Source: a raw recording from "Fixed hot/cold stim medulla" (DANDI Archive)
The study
The authors image neurons in live larval zebrafish by two-photon microscopy while the water flowing past is warmed and cooled, to ask how medulla neurons represent hot and cold. Optical planes were recorded one after another, each in its own run of about the same 18 min sequence.

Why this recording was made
It is one plane (index 2) of fish 92, 5 days post fertilisation, nac -/-, Elavl3-H2B:GCaMP6s, aimed at the medulla; neighbouring regions may be included. It was not chosen for what it shows. The indicator sits in neuronal nuclei: each small spot is a nucleus, brighter when its neuron is active. One grey panel, 0-1068 s, 171 frames, each a 6.3 s average, so faster changes are blurred. Pixels 0.893 µm; fixed contrast, gamma 0.75, light smoothing; no motion or bleaching correction. Speckle is photon noise; focus may drift; the view may be rotated or mirrored. Approximate water temperature: 24 °C at start; 18.7 by 78 s; 24.6 by 102 s; 29.8 by 165 s; 27.9 by 196 s; 33.4 by 214 s; 31 by 319 s; 18 from 413 to 497 s; about 25 from 537 to 624 s; about 31 from 651 to 736 s; 25.2 by 802 s; about 18 from 919 to 970 s; 28 by 1003 s; 24.5 by 1049 s; 29.8 at end.
Question: does the fluorescence of nuclei in this plane change with water temperature, and if so when and where?

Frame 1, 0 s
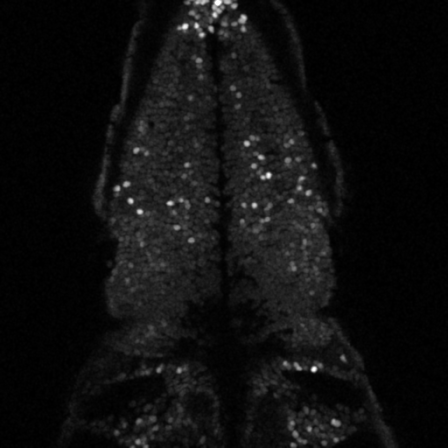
This is the brain of a 5-day-old zebrafish, probably with the medulla tapering toward the spinal cord at the narrow end and the cerebellum and midbrain at the broad end. The elavl3 promoter drives H2B-GCaMP6s in most neurons, so the two halves appear as packed nuclei on either side of a dark midline, while fibre-rich neuropil stays dark. When a neuron fires, calcium enters and reaches the nucleus, and the indicator brightens; the nuclear signal is slow, so it reports sustained activity rather than single spikes.

In larval zebrafish, other work shows that temperature-sensitive trigeminal neurons relay heat to the medulla, where circuits convert temperature and its rate of change into swimming commands. Here the water will be cooled and warmed repeatedly, to test whether neurons follow hot, cold or the change itself.

At about 24 °C, most medullary nuclei are dim, and a sparse set is bright: scattered groups in both halves of the mid-medulla, a tight cluster at the narrow end, and more nuclei near the broad end. These may be tonically active neurons, but strong indicator expression would look the same. One frame cannot separate them; changes with temperature will.

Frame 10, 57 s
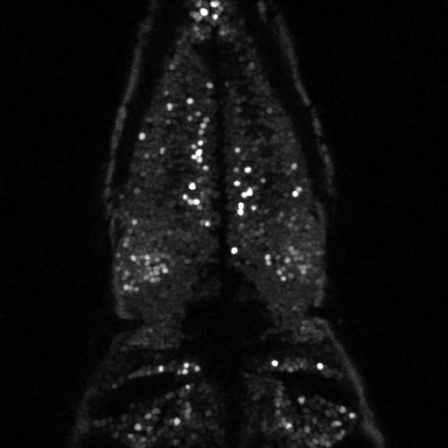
Neurons on both sides of the medulla become strongly active while the water is being cooled toward 18.7 °C. From 13 to 25 s most medullary nuclei are dim. Around 38 s a few near the midline begin to brighten, and by 50 s they form two intense columns flanking it that persist at 57 s. Lateral clusters nearer the broad end rise too, more slowly and less strongly, as do a few nuclei in the row beyond the medulla. The same nuclei were in view and dim at 25 s, so calcium rather than focus explains this rise.

The synchrony across the midline suggests shared input. Cold-sensitive neurons, cells tracking falling temperature, or premotor neurons engaged by swimming or arousal could all respond this way; one cooling step cannot separate them, or exclude spontaneous activity.

The nuclei bright at 0 s cannot be followed, because the tissue shifted before 13 s; contrary to the earlier note, their disappearance says nothing about temperature.

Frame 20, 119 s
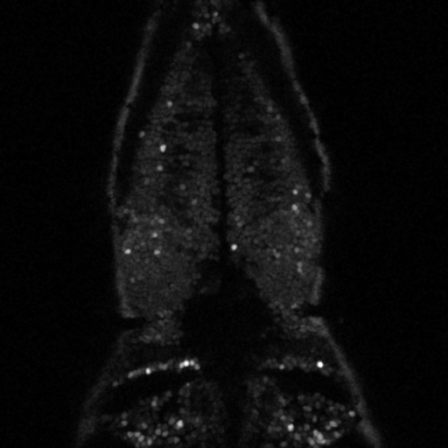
The midline columns stay active through the coldest point and fall silent during rewarming, so their activity follows this cold pulse. They fill in on both sides from 57 to 75 s as water approaches 18.7 °C, while the narrow-end cluster and lateral patches also strengthen. The columns remain strong at 88 s, with rewarming under way, but have collapsed by 101 s near 24.6 °C. The lag may partly reflect slow clearance of nuclear calcium. Because cold was not held, falling temperature and low temperature remain inseparable.

A different, smaller population lights up as the water warms: a lateral cluster in one half by 88 s, then a few nuclei opposite at 101–107 s, mostly fading by 119 s. These may track warming or fire on release from cold-driven inhibition. The plane shifts slightly around 88 s and again by 119 s, so single nuclei are hard to match, but loss of both columns is probably neural. At 119 s, part of the row beyond the medulla, probably cerebellar, brightens mainly on one side.

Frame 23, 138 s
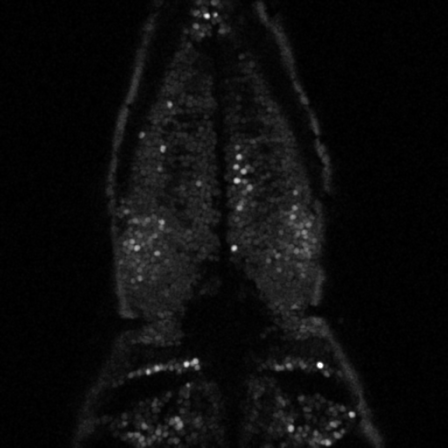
Medullary neurons become active again, with a strong left-right bias, before the water has warmed appreciably. The water drifts down from 24.6 to about 23.6 °C between 102 and 136 s, and heating starts only then. Beside the midline, a loose column in one half is quiet at 126 s, begins to brighten at 132 s and is intense by 138 s, while its counterpart across the midline stays almost dark. Lateral clusters nearer the broad end rise on both sides, one clearly by 132 s and the other by 138 s, when the narrow-end cluster also brightens. The tissue at 138 s lines up with that at 119 s, so refocusing cannot easily explain these gains.

Because the first gains come during slight cooling, warming did not start them. The water probably cools both sides alike, so a one-sided column suggests more than simple thermal drive: perhaps premotor neurons engaged in a turn, or spontaneous activity, though no behaviour is visible. About half of the column's nuclei sit where cold-active nuclei lay at 57 s, so that region is probably not exclusively cold-responsive, although the depth differs. The later lateral rise at 138 s could include an early response to heating.

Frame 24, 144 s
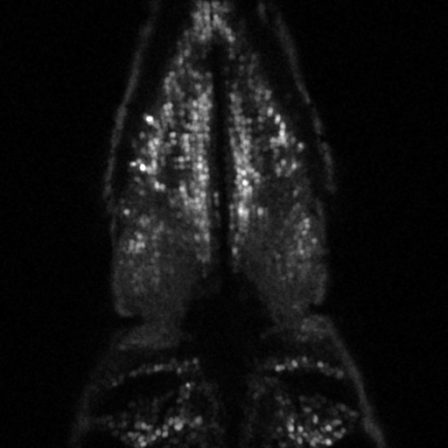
Neurons along most of the medulla become active together within about 10 s of the start of heating, with the water only near 25 °C (interpolated), so the one-sided bias at 138 s has given way to recruitment of both halves. Within one 6.3 s step, dense columns light up on both sides of the midline, along with lateral groups in the mid-medulla and the narrow-end cluster. The lateral clusters nearer the broad end do not join this surge; they look softer and no brighter, and the probable cerebellar row is partly dimmer.

Such abrupt, widespread activity after so little warming, in a region already partly active before heating began, suggests a network event, perhaps a strong swim or struggle, rather than graded heat coding. The midline gap widens and nuclei look smeared or doubled, so the tissue probably moved, and a slightly different depth may contribute to the pattern.

Columns in this region have now been active during cooling and again at the start of warming, which favours motor or arousal drive over cold coding, though I cannot match individual neurons.

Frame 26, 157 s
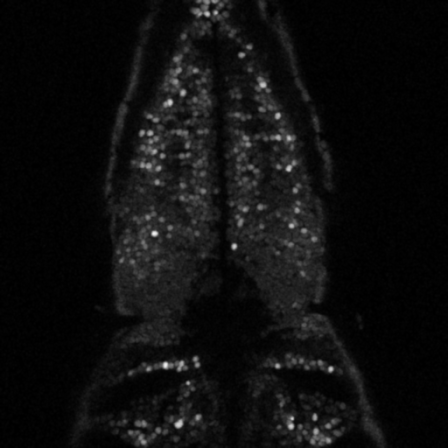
Activity in the medullary columns is sustained through 151 s, but its apparent end by 157 s cannot be read as neurons falling silent. At 151 s both columns are as strong as before or stronger, and more lateral groups in the mid-medulla join, as the water passes about 27 °C (interpolated). One step later, still warming, the columns are dim and scattered nuclei remain bright in both halves.

The midline gap closes and nuclei turn crisp in that same step, so a different depth has probably come into view. Nuclear calcium also usually clears over several seconds, making simultaneous silencing everywhere less likely. Because the surge began with the reverse shift, I give less weight than before to the 144 s reading of a sudden network event.

The probable cerebellar row, which stays in place, brightens on both sides by 157 s. That could be warming, a motor-related response or refocusing; repeats must decide.

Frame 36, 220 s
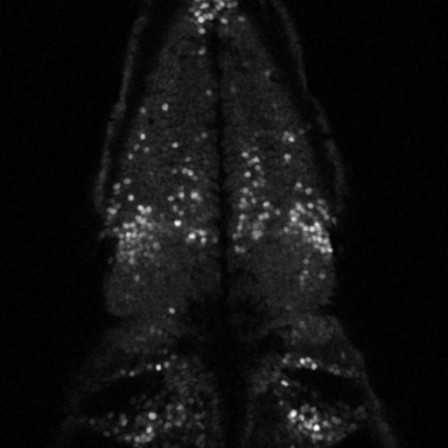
Heat now recruits medullary neurons on both sides, most strongly in the lateral clusters nearer the broad end. These clusters are moderately active at 170-188 s, around the 29.8 °C peak and during slight cooling. By 220 s, after the rapid climb to about 33 °C, they are densely bright, and groups beside the midline have joined them. Several individual nuclei line up between 176 and 220 s, so this gain is probably calcium rather than refocusing. It strengthens the lateral clusters as warming-responsive, though high temperature, heating rate and heat-evoked motor drive remain inseparable. Smearing at 207 s, during the steep rise, suggests the fish moved.

The widespread activity toward the narrow end has meanwhile subsided. Landmarks at 157 s reappear at 201 s, but most surrounding nuclei are dimmer although both moments are near 28 °C (interpolated). Absolute temperature alone therefore does not set their activity; the earlier brightness may have been calcium lingering from the surge. The probable cerebellar row shows no added response at 220 s.

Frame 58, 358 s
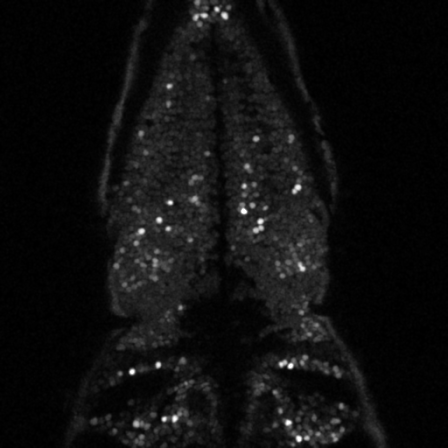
The lateral heat response fades while the water is still hot, and a different set of neurons takes over once it cools. The lateral clusters thin on both sides from 245 s and are nearly gone by 314 s, at about 31 °C, hotter than the earlier 29.8 °C peak. Part of the early loss may be a focus shift, but individual nuclei line up from 264 to 333 s, so the later decline is mostly neural. These neurons therefore probably adapt or signal heating more than steady heat, although the water also cools slightly. A triplet beside the midline stays bright.

Neurons in both midline columns are active in this hot water too. They brighten from 239 to 270 s, at 32-33 °C, and fade by 314 s. Most coincide with nuclei bright in the first cold pulse, so the columns cannot be a pure cold signal; motor or arousal drive could recruit them in both conditions.

By 358 s, at about 26 °C and falling (interpolated), dim groups appear laterally in both halves, closer to the cerebellum than the heat clusters were. The narrow-end cluster, midline nuclei mainly in one half and the probable cerebellar row brighten too, while a lateral nucleus bright since 264 s dims. This favours cooling-driven recruitment, although the columns are largely quiet.

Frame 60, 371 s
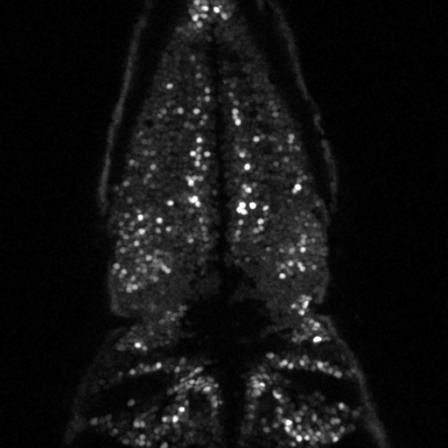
Cooling recruits neurons beside the midline on both sides again, as in the first cold pulse, strengthening the case for a repeatable cooling-related response. At 364 s a few mid-medullary groups that were already faint at 358 s brighten. By 371 s they are intense, and active nuclei extend in two looser columns toward the narrow end. The lateral clusters nearer the cerebellum also gain nuclei on both sides, as do groups at the medulla's broad edge and in the arcs beyond the probable cerebellar row.

The water is only near 24 °C (interpolated), about where most of the medulla was dim at the start. Strong cold is therefore not needed, and falling temperature, or relief from heat, explains this better than absolute cold. The sudden spread during a steady ramp still allows a swim or arousal event. The triplet and lateral pair stay in place, so refocusing is unlikely to explain the columns, although the triplet dims slightly. The coming cold hold can separate cooling from cold.

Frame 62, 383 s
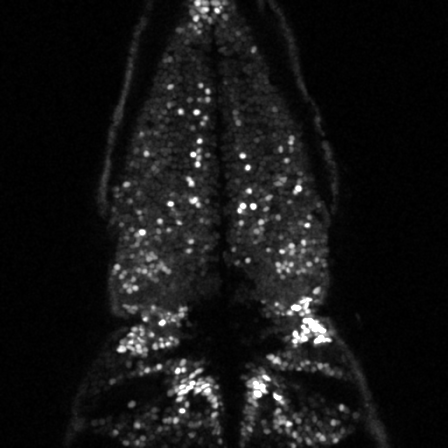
Continued cooling, to about 22 °C (interpolated), now drives neurons at the medulla's broad edge far more strongly than the midline columns. On one side, the edge groups already active at 371 s become intense by 377 s and gain more nuclei by 383 s. Their counterparts opposite rise later and less strongly. The arcs beyond the probable cerebellar row brighten on both sides by 377 s and hold, and the narrow-end cluster strengthens. The row itself gains little, so recruitment is regional.

Meanwhile the columns thin, especially in one half, where an elongated group near the midline fades by 383 s, although several bright nuclei persist. Their early peak during a continuing ramp suggests a brief motor or arousal event, or fast adaptation, more than cold level. The progressive edge rise is a better candidate for a cooling or cold signal; these may be cerebellar granule cells, receiving sensory or motor input. Nuclei beside the midline stay in register, so refocusing is an unlikely main cause.

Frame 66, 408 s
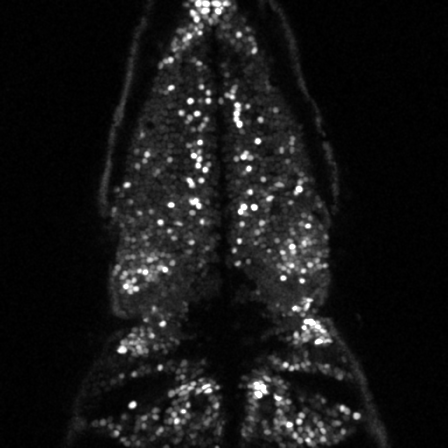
Neurons of the medulla are recruited more strongly as the water nears its coldest, from about 22 to 18.7 °C (interpolated), while the broad-edge groups decline. Beside the midline, the elongated group that had faded by 383 s starts to return at 396 s and is intense by 408 s, with smaller gains opposite. The lateral clusters nearer the cerebellum strengthen on both sides, and from 402 s activity extends from the narrow-end cluster along both margins.

The broad-edge groups dim steadily from about 390 s on both sides, so I correct the last note: they are not a simple readout of cold or falling temperature, and probably adapt or followed a passing motor event. The midline and lateral gains, building over several steps as in the first pulse, better fit a cold-related signal, though swimming remains possible. The triplet and lateral pair stay in register, making refocusing an unlikely main cause. The cold hold will test whether this activity persists.

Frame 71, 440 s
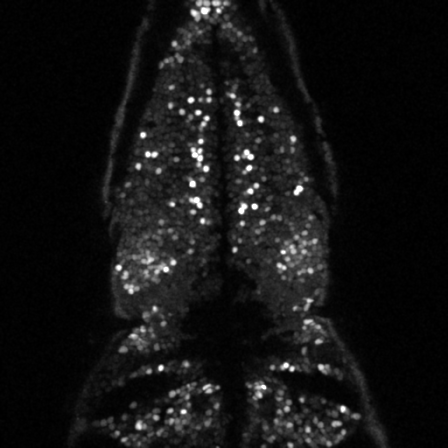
Many medullary neurons beside the midline stay active through the first 27 s of the 18 °C hold, so at least part of their response outlasts the fall in temperature. Bright nuclei persist in both columns at 440 s, whereas the columns collapsed within about 13 s during the first rewarming; lingering calcium alone therefore explains this poorly. Cold or slow adaptation fits better, although some of these nuclei may be tonically active.

Other groups adapt. The elongated midline group loses members, activity along the narrow-end margins fades from about 427 s, and the broad-edge groups and inner arcs keep declining. The lateral clusters nearer the cerebellum weaken only modestly and remain active on both sides.

From 427 to 440 s, a few lateral mid-medullary nuclei brighten, mainly in one half, and the probable cerebellar row gains on both sides. These could be delayed cold responses, but crisp nuclei appearing while others vanish also suggests slight focus drift; the midline nuclei stay largely in register.

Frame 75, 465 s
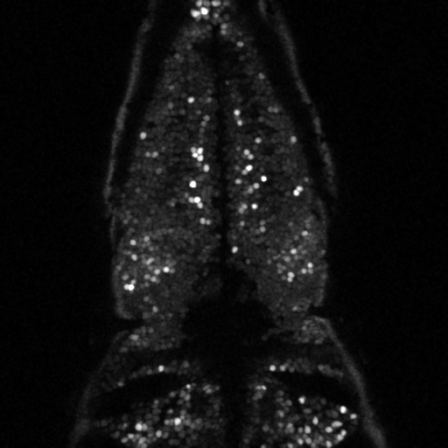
Most cold-recruited medullary neurons now adapt while the water stays near 18 °C. In both midline columns, nuclei dim step by step from 446 to 465 s, most completely toward the narrow end. The lateral mid-medullary nuclei that brightened before 440 s mostly fade as well, so they were transient rather than sustained cold responders. Many survivors keep their positions, so the midline decline is mainly falling calcium.

A compact group and a few neighbours beside the midline in one half stay bright, with fewer opposite. They could encode sustained cold or be tonically active; rewarming should separate these. One nucleus in the opposite column instead switches on around 452 s and persists, while another nearby peaks and fades, so not every neuron follows the general decay.

The lateral clusters nearer the cerebellum thin on both sides, weakening the case that they report cold level. Their membership changes abruptly at 459 s, so slight refocusing may contribute there. The broad-edge groups and part of the probable cerebellar row also dim.

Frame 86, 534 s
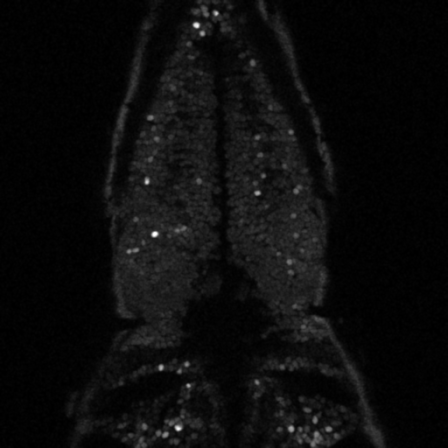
Rewarming ends the remaining cold-associated activity in the medulla. The compact midline group and its neighbours hold a steady brightness through the rest of the 18 °C hold and at 503 s. They dim modestly by 509 s, near 20 °C (interpolated), and in both halves they are largely lost by 521 s, near 22 °C, and almost dark by 534 s. The surrounding nuclei stay in register through this decline, so it is mainly falling calcium rather than refocusing. The steady activity during the hold and its loss with warming argue against purely tonic firing and fit withdrawal of cold drive.

The lateral clusters nearer the cerebellum persist at 477-490 s, so their thinning at 465 s was not steady adaptation. They weaken from 503 s, as the water begins to warm, which restores some support for a cold-related signal.

One lateral nucleus brightens from 521 to 534 s, but no broad warming response appears. The probable cerebellar row keeps several bright nuclei, while the arcs beyond it dim.

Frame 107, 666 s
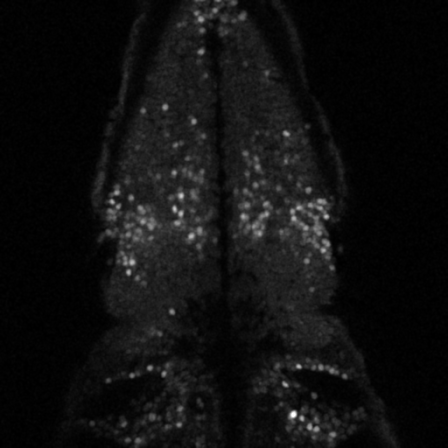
Heating recruits medullary neurons on both sides again, much as it did at 220 s. At 641 s, near 29 °C (interpolated), one lateral cluster is strong and its counterpart sparse; by 666 s, just past a peak of about 31.7 °C, both are dense and groups flanking the midline have joined. Many nuclei coincide with those bright at 220 s, at a similar depth, so the same neurons probably respond to both heatings, although swimming remains possible. The focus clearly changes between 622 and 641 s, and probably somewhat afterwards, so onset and size are uncertain.

The preceding 25 °C hold was not quiet. The lateral regions gain nuclei gradually from 553 to 622 s, perhaps a delayed response to rewarming, so their activity does not simply follow absolute temperature. At 597 s, within one step, midline columns and scattered lateral neurons brighten together; they are fading by 603 s and mostly quiet by 609 s in the same plane. With temperature steady, this favours a spontaneous, motor or arousal event and weakens any cold-specific reading of column activity. Probable cerebellar row neurons rise from about 585 s, before this event, and remain bright at 622 s.

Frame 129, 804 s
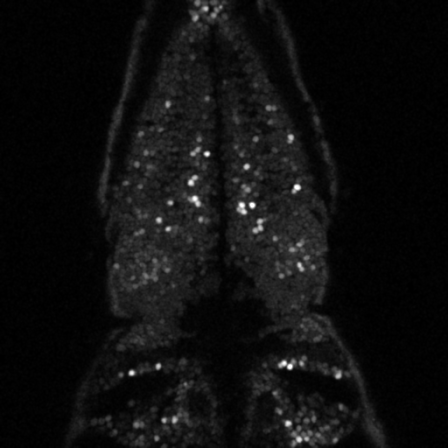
The heating response fades while the water stays near 31 °C, and cooling then recruits different neurons, repeating the sequence of 314-383 s. From 691 to 710 s, with many nuclei in register, one lateral cluster dims while its counterpart holds or gains slightly; both are weaker by 735 s. Adaptation or sensitivity to heating thus remains likelier than a readout of hot level. The clusters are absent by 760 s, although a probable focus change then hides how much cooling contributed.

At 773 s, with the water falling through about 28 °C (interpolated), the broad-edge groups suddenly brighten, mainly on one side, together with the arc beyond the row, and fade by 798 s. This is a smaller repeat of the surge at 377-383 s, in largely the same place. Both followed long heat, so the groups may signal cooling or relief from heat, directly or through swimming.

Between 779 and 804 s, as the water cools to 25 °C, nuclei already visible beside the midline brighten in both halves, along with a lateral pair. Lateral groups closer to the cerebellum also emerge on both sides, as they did near 26 °C in the previous cooling. This strengthens a response to falling temperature without strong cold. A few probable cerebellar row neurons are bright too.

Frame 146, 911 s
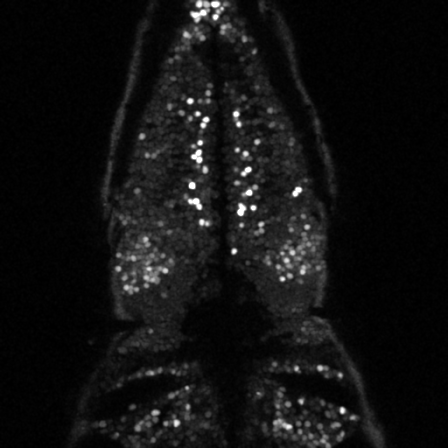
Strong cold recruits medullary neurons on both sides for a third time, after a pause that matches a pause in the cooling. The nuclei beside the midline, active near 25 °C at the end of the previous ramp, weaken by 842 s and are mostly dim by 854 s, while the water only drifts between 25 and 24 °C. Cooling resumes at about 863 s; several nuclei return by 873 s, near 23 °C (interpolated), then both columns intensify through 892 and 911 s, near 19 °C. The lateral clusters nearer the cerebellum also become dense, and activity extends from the narrow-end cluster along both margins.

The lull during nearly steady temperature and the prompt return with renewed cooling suggest that falling temperature drives these neurons, while the continued growth toward 19 °C allows a contribution from cold itself. Swimming or arousal remains possible. Nuclei are largely in register from 854 to 911 s and a lateral pair stays bright throughout, so the rise is mainly calcium.

The broad-edge groups show no surge, unlike during the coolings that began from about 31 °C, so cold itself is not what drives them. The probable cerebellar row shows no consistent gain, while the arcs beyond it brighten.

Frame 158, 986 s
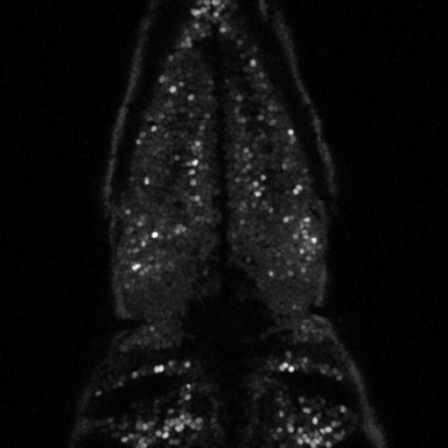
Midline neurons of the medulla sustain their cold response through the 18 °C hold, then dim sharply on both sides as the water rewarms. Both columns stay intense from 911 to 961 s with most nuclei in register, so falling temperature is not needed to maintain them. This strengthens a cold-related signal and shows that the decline at 446-465 s was not a fixed adaptation time, though prolonged arousal remains possible. Some members dim by 974 s, more in one half, and nearly all the strong signal is gone by 986 s, near 22 °C (interpolated), echoing the first pulse and the loss by 521 s. Tissue landmarks stay matched from 974 to 986 s, so this silencing is mainly falling calcium.

The lateral clusters nearer the cerebellum behave differently, peaking around 936 s and weakening by 961 s while still cold, which suggests adaptation.

At 986 s other lateral nuclei stand out, and bright neurons in the probable cerebellar row and the arcs differ, while a lateral pair remains in place, dimmer. Some of the newly bright nuclei may be early responders to warming.

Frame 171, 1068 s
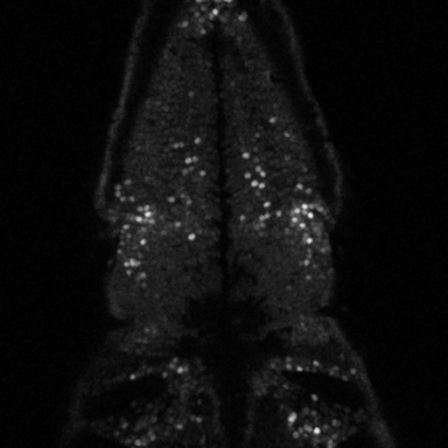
Heat recruits some of the same medullary neurons twice in a minute, the clearest sign yet that nuclear calcium here follows warming. At 1011 s, on a brief plateau near 28.4 °C, lateral clusters and small groups flanking the midline are bright in both halves. Many of these nuclei dim through 1030 and 1043 s, as the water cools to about 25 °C (interpolated). Nearly all are bright again by 1062 s, near 28 °C, and stronger at 1068 s near 29.8 °C. Matching positions make calcium the main explanation, though slight refocusing may deepen the dip, and heat-evoked swimming or sensitivity to heating rate remains possible.

During the mild cooling, lateral nuclei closer to the cerebellum brighten and the probable cerebellar row gains, mainly on one side by 1043 s; both could be responses to cooling or relief from heat. The dense midline columns stay silent, so mild cooling after so brief a warming does not recruit them. The row's gain may partly reflect focus. The new pattern between 986 and 1011 s includes a probable depth change, so the onset of warming recruitment is uncertain.

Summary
In larval zebrafish, other work shows that trigeminal neurons carry temperature signals to the hindbrain, where circuits help set swimming. Here, H2B-GCaMP6s reports sustained activity in individual neurons. The medulla recruited partly different populations during cooling and heating. Columns flanking the midline became active in the first cooling (38-88 s), collapsed by 101 s, and were active again at 371-503 s and 892-974 s, in largely the same nuclei. Lateral clusters nearer the cerebellum joined them each time. Heating recruited other lateral clusters and groups beside the midline at 220, 641-666, 1011 and 1068 s; these responses faded during long heat, by 314 and 735 s. Cooling from about 31 °C recruited further neurons (358-383 and 773-804 s), including groups at the medulla's broad edge. Some activity did not follow temperature simply: a one-sided column that began before heating (132-138 s), the widespread surge that followed (144-151 s), midline activity in hot water (251-302 s) and a brief event at a steady 25 °C (597 s), perhaps linked to swimming or arousal.

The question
Yes for many nuclei, regionally and on both sides. For cold, the clearest evidence is the midline columns: they rose in all three coolings and dimmed with all three rewarmings (88-101, 509-534 and 974-986 s) while nuclei stayed in register. A nearby plane of the same fish, recorded in another run, showed the same. They are not purely cold neurons, because most were also bright at 270 s in water near 32 °C. Their lull at 854 s, when cooling paused, suggests sensitivity to falling temperature, yet they stayed active through steady 18 °C. For heat, the best evidence is matched nuclei in lateral clusters and midline groups that were bright at 1011 s, dimmed by 1043 s and returned by 1062-1068 s, and the many nuclei bright at both 220 and 666 s. Level, rate and motor drive remain inseparable. The image shifts with temperature, and depth changes obscure some transitions (101-119, 138-157, 622-641, 735-760, 986-1011 s). The probable cerebellar row shows no consistent response.

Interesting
1. Groups at the medulla's broad edge, possibly cerebellar granule cells, surged with the arcs at 377-396 s and, more weakly, at 773-792 s. Both times the water was cooling from about 31 °C; neither cooling from 24 to 18 °C recruited these groups, and the nearby plane showed the same rule. They may signal relief from heat, or swimming it evokes. The events are clear; identity and cause are guesses. Granule-cell labelling and tail recording, with equal cooling steps from different starting temperatures, would test this.

2. The midline columns fell to about 60% of their brightness within the second cold hold (440-465 s), then held steady, but lost only about a tenth through most of the third (936-961 s). Cold responses may depend on thermal history or internal state; the second hold followed cooling from strong heat. I am moderately sure of the difference. Identical repeated holds in randomised order, with volumetric imaging, would test it.

3. One column began to brighten at 132 s, before heating started, and was intense at 138 s while its counterpart stayed almost dark; both halves joined by 144 s. The nearby plane showed no such surge at this point in its own run, so it was probably not driven by temperature. It could be turn-related premotor activity, but it happened once and confidence is low. Tail tracking, then ablation of these cells, would test whether they bias turns.

